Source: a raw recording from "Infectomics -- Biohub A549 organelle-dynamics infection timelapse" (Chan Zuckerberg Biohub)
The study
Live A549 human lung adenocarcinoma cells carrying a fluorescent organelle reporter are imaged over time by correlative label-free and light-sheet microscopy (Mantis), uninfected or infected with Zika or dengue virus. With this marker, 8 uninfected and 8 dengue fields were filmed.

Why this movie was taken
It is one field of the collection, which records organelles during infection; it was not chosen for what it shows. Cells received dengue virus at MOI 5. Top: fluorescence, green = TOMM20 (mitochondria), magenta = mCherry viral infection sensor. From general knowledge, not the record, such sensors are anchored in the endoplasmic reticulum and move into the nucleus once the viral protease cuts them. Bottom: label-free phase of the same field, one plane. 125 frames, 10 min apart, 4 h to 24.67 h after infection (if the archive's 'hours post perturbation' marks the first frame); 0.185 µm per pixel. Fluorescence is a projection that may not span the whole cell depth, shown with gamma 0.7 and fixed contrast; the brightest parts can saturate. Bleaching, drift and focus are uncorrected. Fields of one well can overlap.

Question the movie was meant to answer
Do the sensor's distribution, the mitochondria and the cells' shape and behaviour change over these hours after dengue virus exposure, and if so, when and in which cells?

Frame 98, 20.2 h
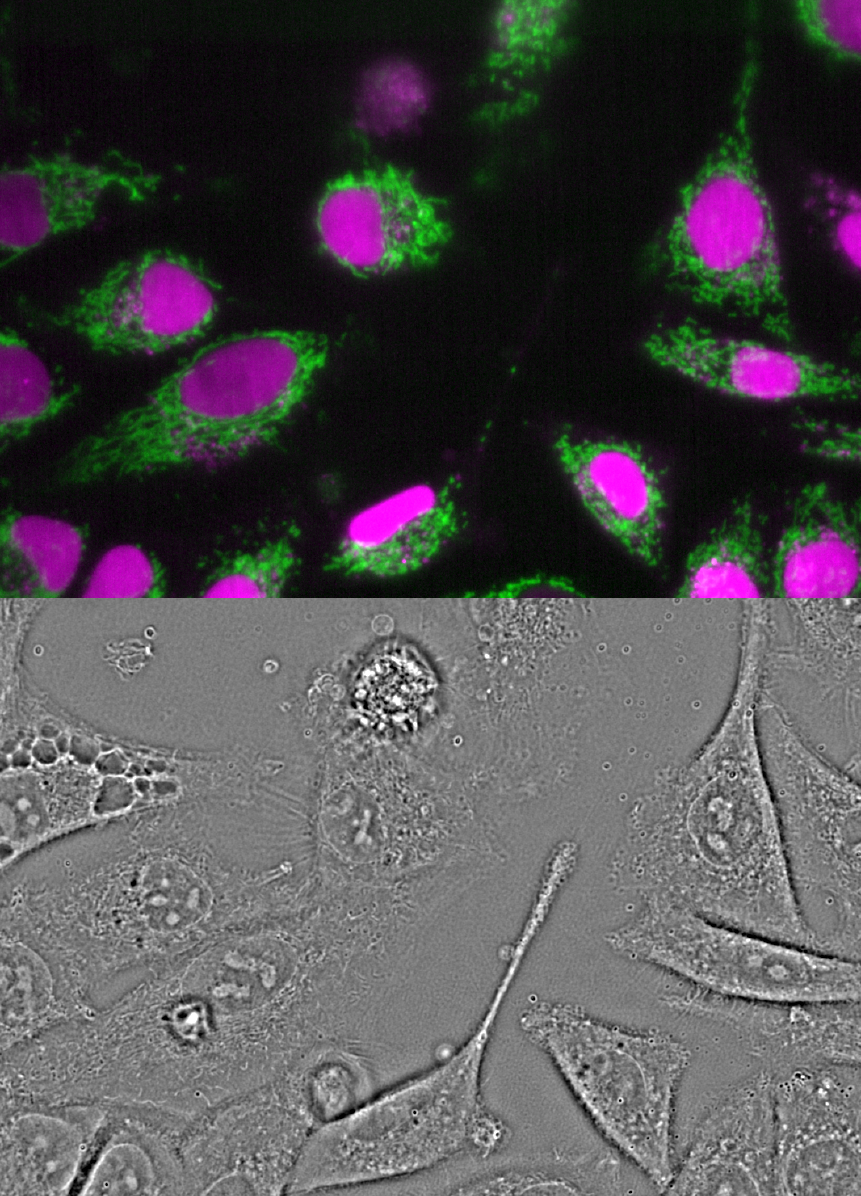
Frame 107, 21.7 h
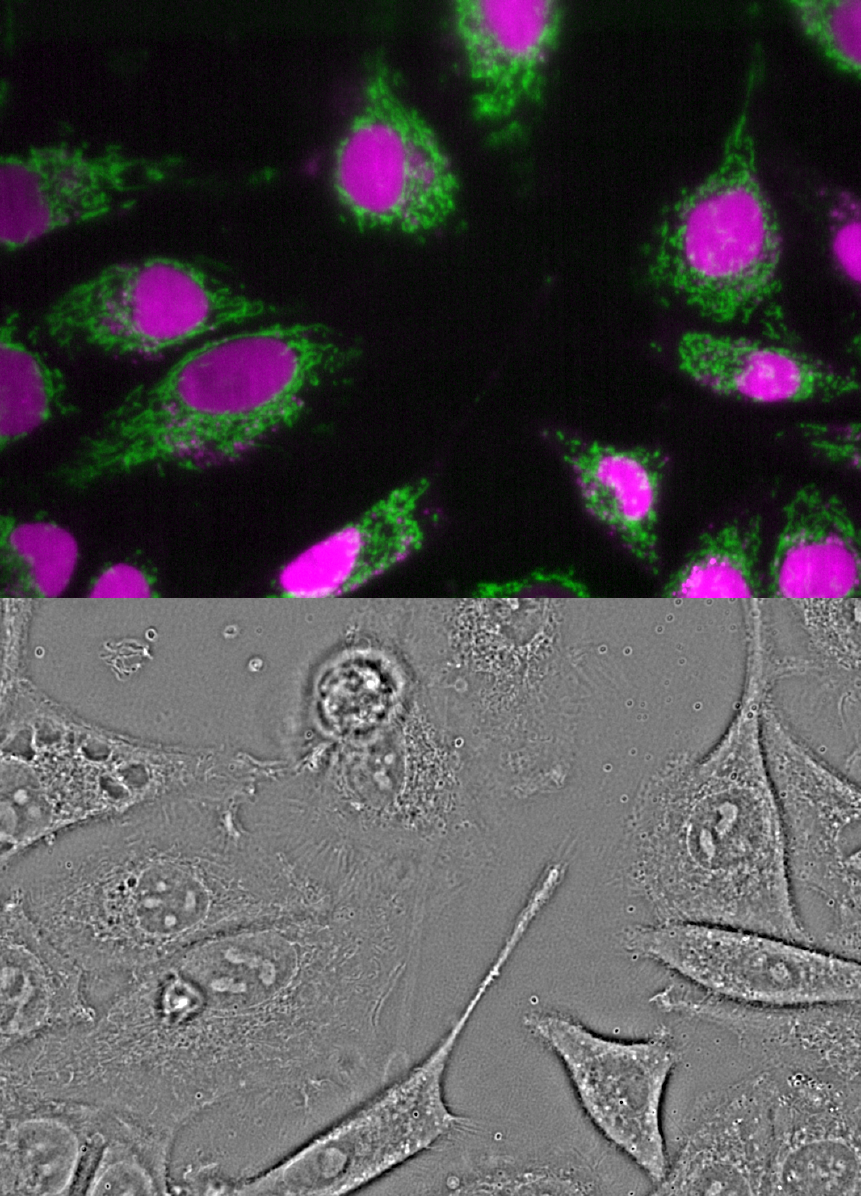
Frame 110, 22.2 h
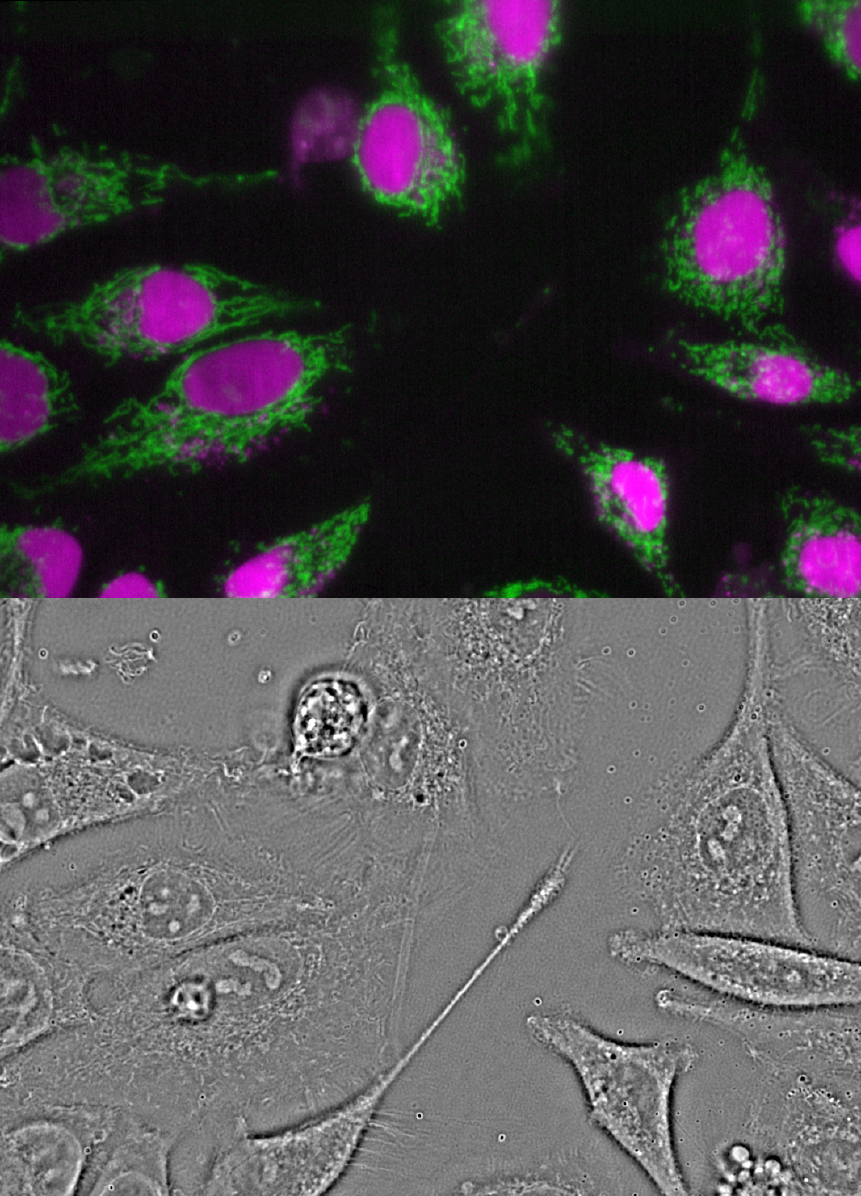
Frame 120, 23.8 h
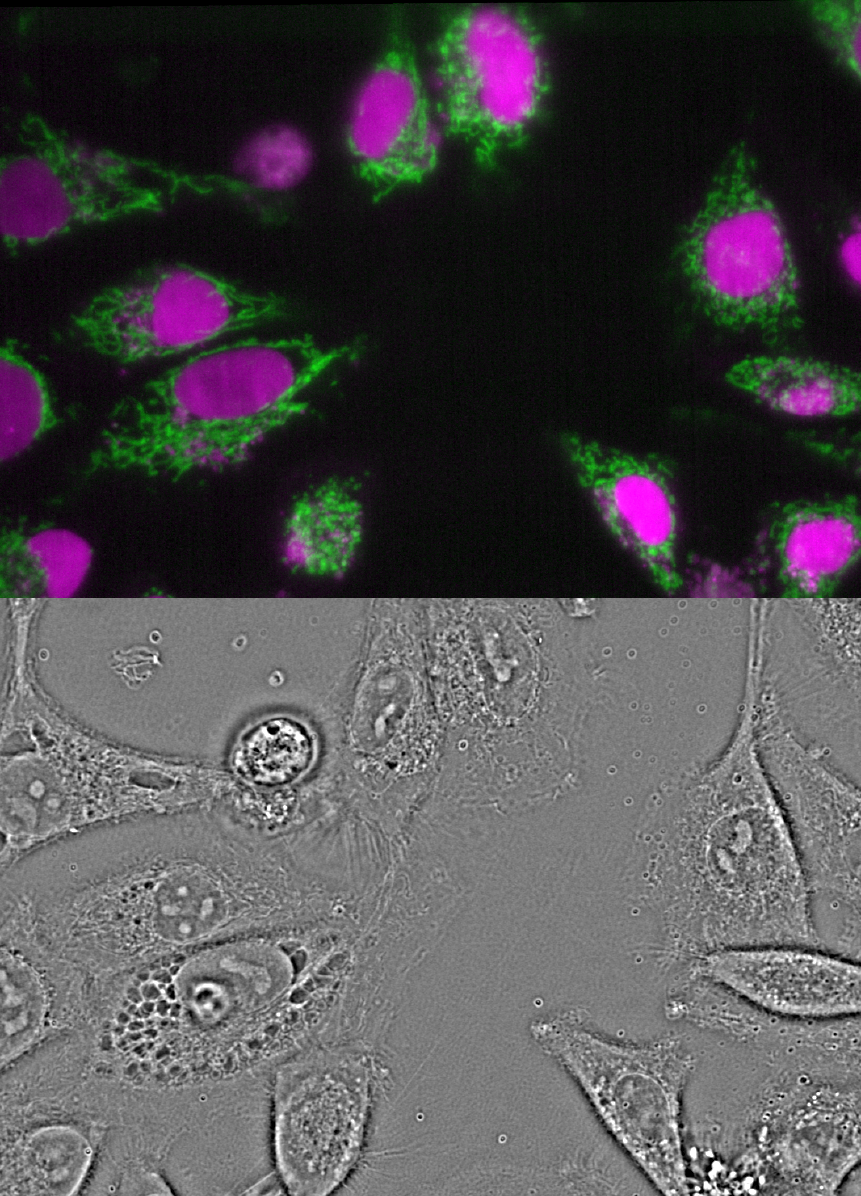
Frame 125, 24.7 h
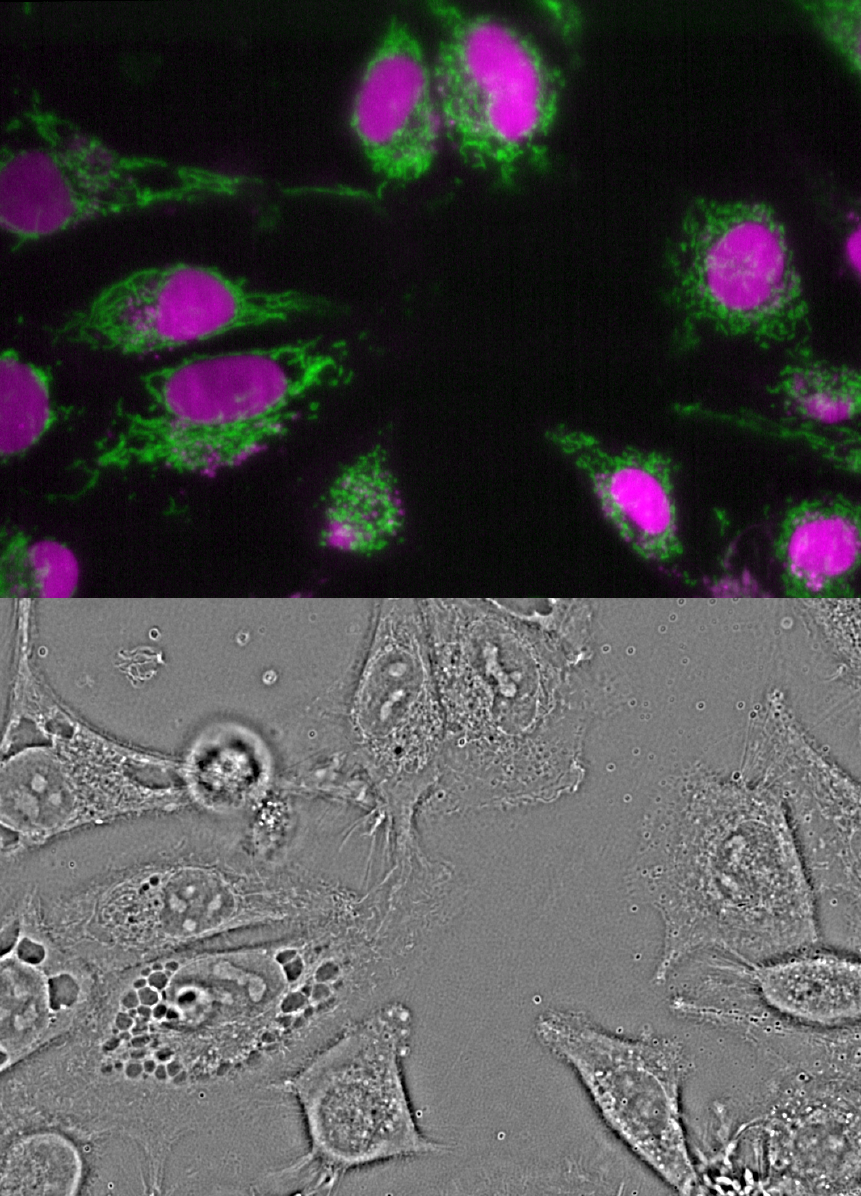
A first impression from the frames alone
The brightest nucleus loses its sensor without mitosis or death, possibly with a nucleus still present in phase. This nucleus was at the top of the recorded range for about 10 h and was squeezed into a rod twice (about 13 h and 19.5-20.5 h). After the tail recoils, the mCherry shrinks to a small peripheral patch by 23.3 h, and the cell respreads by 24.7 h with punctate TOMM20. In phase at about 23.8-24.7 h the cell centre seems to hold a rounded, nucleus-like outline. If so, the nucleus is near focus but empty of sensor, which weakens the tilted-nucleus explanation and favours loss of soluble mCherry from the whole cell, since the cytoplasm hardly brightens. Repeated deformation and the tail recoil could predispose to a nuclear or plasma membrane rupture that reseals. It is also possible that the nucleus left through the lower border and that the remaining body is a nucleus-free fragment or a different cell.

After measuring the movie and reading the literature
Bright nucleus probably moves out of imaged slice
A dengue-exposed lung cancer cell seems to lose the glow of its nucleus within about 30 minutes, but the nucleus outline disappears at the same time and mitochondria fill its place, as also happens in one neighbour and in one thick uninfected cell, so the nucleus most likely moved out of the imaged layer, though no depth images were available to prove it.

The tests that would settle this, a z-stack or nuclear stain, could not be run, so the cause below is inferred.

What is seen, in one cell: after its tail recoils near frame 113, the bright sensor-filled nucleus shrinks to a hazy patch between frames 115 and 118 (23.0-23.5 h). Bright area falls from 3812 to 1612 pixels and summed mCherry from 2502 to 1119, while TOMM20 is kept. There is no mitosis or death, the nucleus is then inside the field, and 4 of 4 neighbouring nuclei change by 7% or less to frame 120; later they dim by 6-24% from frame 115.

The first reader's case rested on a nucleus still visible in phase without its sensor. It is not there. Nucleus and nucleolus are visible to about frame 114, faint at 115 and gone from 116, replaced by coarse granules without a rim, where mitochondria also appear. Phase and fluorescence agree that the nucleus left the recorded slice.

The same joint loss occurs in a second infected cell without tail recoil (2 of 2 such cells found in this movie). In one uninfected field, 1 of 4 clustered thick cells loses its phase nucleus and its TOMM20 hole, though that measure fluctuates. Infection is therefore not needed for a nucleus to leave the slice; that field has no nuclear sensor, so sensor loss was not tested in it.

Rupture with spill, as in PMC5896979, predicts a cytoplasmic rise of about 0.18; the rise seen is about 0.01. In the one mitosis measured, real release raised the bright fraction of the cell from 52% to 89%; here it fell from 57% to 43%. The small rise leaves a minor leak possible.

Against my reading: cell thickness was not measured, the cell's area does not shrink consistently, TOMM20 does not fall, and the nucleus has not returned by the last frame, despite a partial rebound in mCherry at frame 123. The mitotic cell's summed mCherry fell from 4485 to 1734 and recovered to 5037, which shows that summed projection signal depends on cell shape, but a maximum projection could do this without any missing depth.

Could the projection produce the finding? Yes: the record warns that it may not span the cell depth, and phase is a single plane. I put about 80% on a raised or tilted nucleus, and about 8% on the most novel cases, whole-cell sensor loss or upward loss of the nucleus, that would be new. The finding is mainly a caution for single-cell sensor curves from such projections.

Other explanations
1) Nuclear rupture with sensor kept in the cytoplasm, about 4%. If the lost 1383 units (frames 115-118) spread over about 7800 px, the cytoplasm should rise by about 0.18; non-nuclear median rises from 0.041 to 0.049-0.055. That small rise is real in direction and exceeds the earlier range (0.032-0.046), so a minor leak is not excluded. At mitosis, the positive case (1 of 1), the fraction of cell above 0.1 goes 52 to 89%; here it goes 57 to 43%. 2) Nuclear plus plasma membrane leak with the sensor lost to the medium, about 5%: should leave a nucleus in phase; none seen, but phase is one plane. 3) Nucleus expelled upward or pinched off, about 5%: cannot be told from a raised nucleus without z. Exit through the lower border is unlikely, since the nucleus is in the field at 115-117 and the body then moves inward. 4) Sensor degradation or display change alone, about 3%: would not remove the phase nucleus; neighbours steady to frame 120. 5) Different cell or death, about 3%: continuous frames; unlike the one dying cell.

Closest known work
Nearest opened: PMC5896979: on nuclear rupture NLS-GFP spills into the cytoplasm and returns, and mitosis begins the same way; here almost no spill. PMC9640912 (opened): ER-anchored NLS dengue protease reporter filmed from 4 h after infection, same kind of sensor and nuclear gain from about 8 h; passages read report no sudden nuclear loss. PMC7354628 (opened): dengue and Zika protease alters nucleoporins in fixed Huh-7 cells; no live loss. PMC12341899, PMC13419584 (listing only): motile nucleus-free cells, other settings. PMC4726213 (listing only): vertical shapes of nuclei in isolated cells versus monolayers. Nothing biological is left as new.

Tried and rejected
Global bleaching or focus: 4 of 4 neighbours steady at frames 115-120, then 6-24% lower by 125. Border cropping: rejected for 115-118, not for earlier frames. Overlapping field: registration not convincing. Dark-rimmed ovals without fluorescence in C2_001's field look like debris or pollen, not used. First mitosis measure was confounded by its mask and was redone. Haze ring around the cell: 0.009-0.014 before, 0.012-0.016 after, inconclusive. A second mitosis (from about frame 80) was not measured.

